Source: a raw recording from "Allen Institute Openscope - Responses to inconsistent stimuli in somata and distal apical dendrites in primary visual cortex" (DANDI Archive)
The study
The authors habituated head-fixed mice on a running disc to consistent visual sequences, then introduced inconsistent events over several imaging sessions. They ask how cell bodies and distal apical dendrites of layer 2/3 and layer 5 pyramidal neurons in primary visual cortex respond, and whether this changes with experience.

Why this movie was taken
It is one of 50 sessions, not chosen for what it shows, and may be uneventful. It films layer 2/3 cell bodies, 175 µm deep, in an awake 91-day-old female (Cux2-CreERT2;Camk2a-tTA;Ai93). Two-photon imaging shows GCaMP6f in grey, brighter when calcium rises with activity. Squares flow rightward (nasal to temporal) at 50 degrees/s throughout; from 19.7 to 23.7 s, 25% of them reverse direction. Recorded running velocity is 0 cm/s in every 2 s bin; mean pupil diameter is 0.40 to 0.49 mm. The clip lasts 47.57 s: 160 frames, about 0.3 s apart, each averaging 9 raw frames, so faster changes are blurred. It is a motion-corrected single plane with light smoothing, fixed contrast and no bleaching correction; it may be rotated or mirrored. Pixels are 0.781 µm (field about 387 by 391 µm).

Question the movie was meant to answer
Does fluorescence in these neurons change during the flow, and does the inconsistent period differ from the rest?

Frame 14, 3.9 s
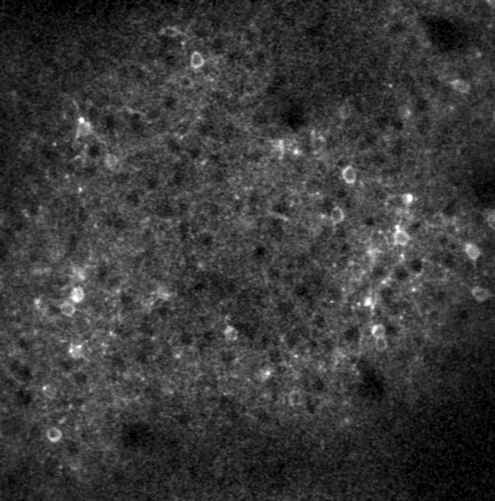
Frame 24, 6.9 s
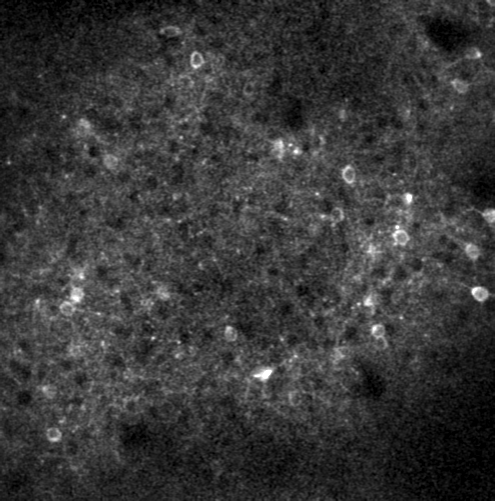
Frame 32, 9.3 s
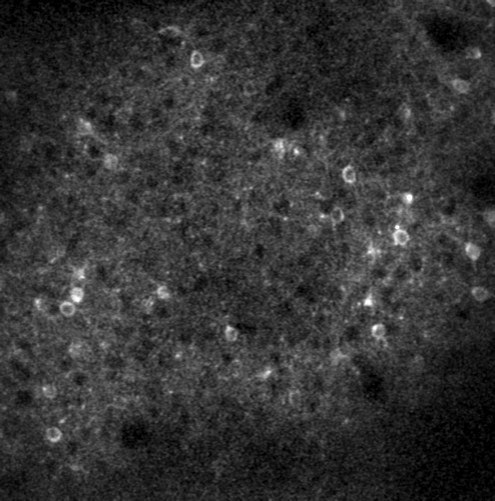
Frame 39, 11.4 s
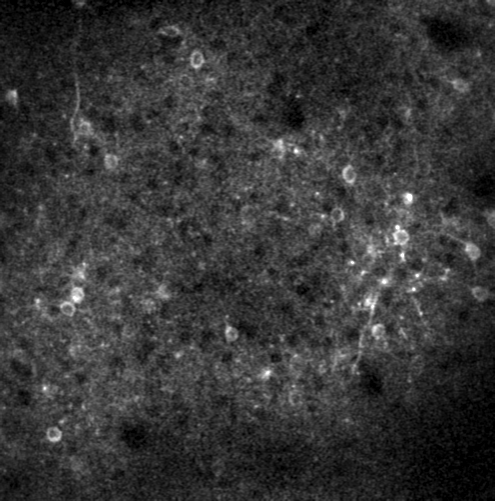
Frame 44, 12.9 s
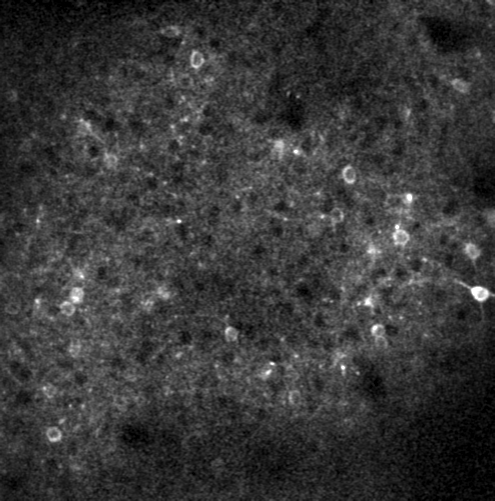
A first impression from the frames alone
Two distant neurons repeatedly burst together. Seen in the frames and notes: each clear rise of the pyramidal-shaped cell (about 3.9, 24.2, 32.6 to 32.9, 35.0 and 46.4 s) falls within about 0.6 s of a burst in the soma below the pair. At 35.0 and 46.4 s both light dendrites in the same averaged frame. The dependence looks one-way, because the soma below also fires without an obvious partner rise (15.9 and 25.7 s). The triangular body joins at 24.2 and 32.6 s. Known from other work: layer 2/3 neurons with shared input or recurrent connections can fire as small ensembles. Inference: these may be members of one ensemble, spanning both flow conditions. I picked the pair after seeing the movie, and the soma below fires often, so chance overlap is a real possibility.

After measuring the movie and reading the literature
Apparent burst partner is two overlapping structures
What looked like one brain cell repeatedly firing with a distant one is two overlapping structures: a thin neurite flashed in four of the five events and the cell body clearly in only one, and the remaining overlap with the distant cell is no more than searching many pairs can give by chance, although a weak real link is not excluded.

The first reader saw a pyramidal-shaped cell and a soma about 175 µm away brighten together five times, and suggested an ensemble. The test that would settle coupling, whole-session traces at 30 Hz, cannot be run here. What can be tested is which structures flashed, and the upper 'cell' proves to be two.

In four of the five events (3.6-3.9, 24.2, 32.6, 35.0 s) a bright point with a thin curving process lights at the edge of the pyramidal body, together with two detached segments 30-47 µm away. In the fifth (46.4 s) the body and its lower-right dendrite light, and the neurite fires about 0.6-0.9 s later. A fit with separate templates gives the neurite z of 13-22 in its events while the body stays at or below 3.2; at 46.4 s the body scores 10.8 and the neurite 2.5. So the body is clear in one of five events and weak in one more (32.6 s). That the neurite is another neuron's dendrite is inferred, not traced.

Does either source follow the lower soma? The body's correlation (0.25-0.37 in tight masks) rests mostly on 46.4 s and falls to 0.10 without it, although small rises at 7.5 and 32.9 s also fall in soma bursts. The neurite's correlation is 0.42-0.49 and exceeds 28 of 28 nearby time shifts, which counts for a real link. Against that, the pair was picked after viewing; it ranks sixth of 741 pairs, and shifted data yield a pair at least that strong 92% of the time, whereas a planted partner is obvious. Only one of five neurite onsets falls in the same frame as a soma onset, the correlation drops to 0.12 without 32-36 s, and both sources are busier in the second half. I put chance with selection at about 60% and weak real co-activity at about 30%.

The day before, the same field offers one neurite event and no clear body event, so it cannot settle either question.

Motion, duplicated frames and brightness changes do not explain the flashes. Single-plane imaging explains why two structures looked like one, and 0.3 s averaging blurs their order. No event falls inside the inconsistent flow.

The dataset paper says traces were neuropil-subtracted and demixed and, by its caption, plots pooled pairwise correlations, but the passages read do not describe this pair. Dendritic transients assigned to the wrong cell are documented (PMC8815790), and layer 2/3 ensembles are established on longer recordings with surrogate tests (PMC8376248). This is an ordinary overlap of sources plus after-the-fact pairing.

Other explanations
1. Weak real co-activity between the neurite's parent neuron and the lower soma (shared drive or ensemble), about 30%. For: zero-lag r 0.42-0.49, above 28 of 28 nearby shifts; the other two movies show excess synchrony (p 0.028, 0.010). Against: one epoch carries it, 1 of 5 onsets in the same frame, 0.26 (p 0.056) the day before.
2. Pyramidal body and lower soma coupled, the stated claim, about 8%. For: body-soma r 0.25-0.47, small body rises at f26, f111, f156 inside soma bursts. Against: clear in 1 of 5 cited events, f12 rise has no soma burst, r 0.10 without f156-157.
3. Neurite and body are one neuron with independent branch events, about 8% (independent of rival 1). For: they touch in the image. Against: neurite z 2.5 or less at the body's strongest frames, body z 3.2 or less in the neurite's events.
4. Neurite and lower soma are one neuron, about 2%. Against: at least 3 soma events without it (f54, 60, 99), and the spot leads at f13 and f82.
5. Motion, focus or brightness artefact, under 2%: no shifts, rings flat.
6. Response to inconsistent flow (19.7-23.7 s), under 3%: 0 of 5 events inside the window; the 24.2 s event follows by 0.5 s, once.

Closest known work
Nearest opened: PMC8815790 (TUnCaT). Its Fig. 1 text describes transients from a dendrite wrongly assigned to a neuron, recognised because their spatial profile does not match the cell. Same phenomenon and same diagnostic; what differs is only that here it produced a false pairing by eye. Nothing is left as new. PMC8376248 (opened): ensembles of layer 2/3 pyramidal neurons in awake mouse visual cortex, functional connections set against 1,000 circular-shift surrogates at 95%; similar cells and test, but many neurons and much longer data. Not opened, abstracts only: PMC5823956 (FISSA), PMC6262979 (assembly detection).

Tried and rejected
Motion, duplicate frames, global brightness: none. Uncorrected circular shifts (p 0.007): not accepted alone, because the pair was picked after viewing. Max-r familywise test (p 0.99) can be too harsh for sparse traces, so redone on standardised z with a planted control (p 0.92). First all-pairs table was dominated by segments of the same neurons, so these were merged. Single body mask replaced by five masks and a two-template fit, which weakened 'body at baseline' to 'clear in 1 of 5, weak in 1 of 5'. Excess population synchrony in this clip: not found (p 0.33). First registration failed on a library argument, rerun in a check.

Processing: averaging 9 raw frames hides order within 0.3 s and can make successive events look simultaneous. The single plane stacks structures a few µm apart in depth, which is how the composite arises. The 48 s excerpt holds only five events and was not chosen for them. Display clipping flattens peaks, so r values are approximate. None of these could create the neurite and body flashes.

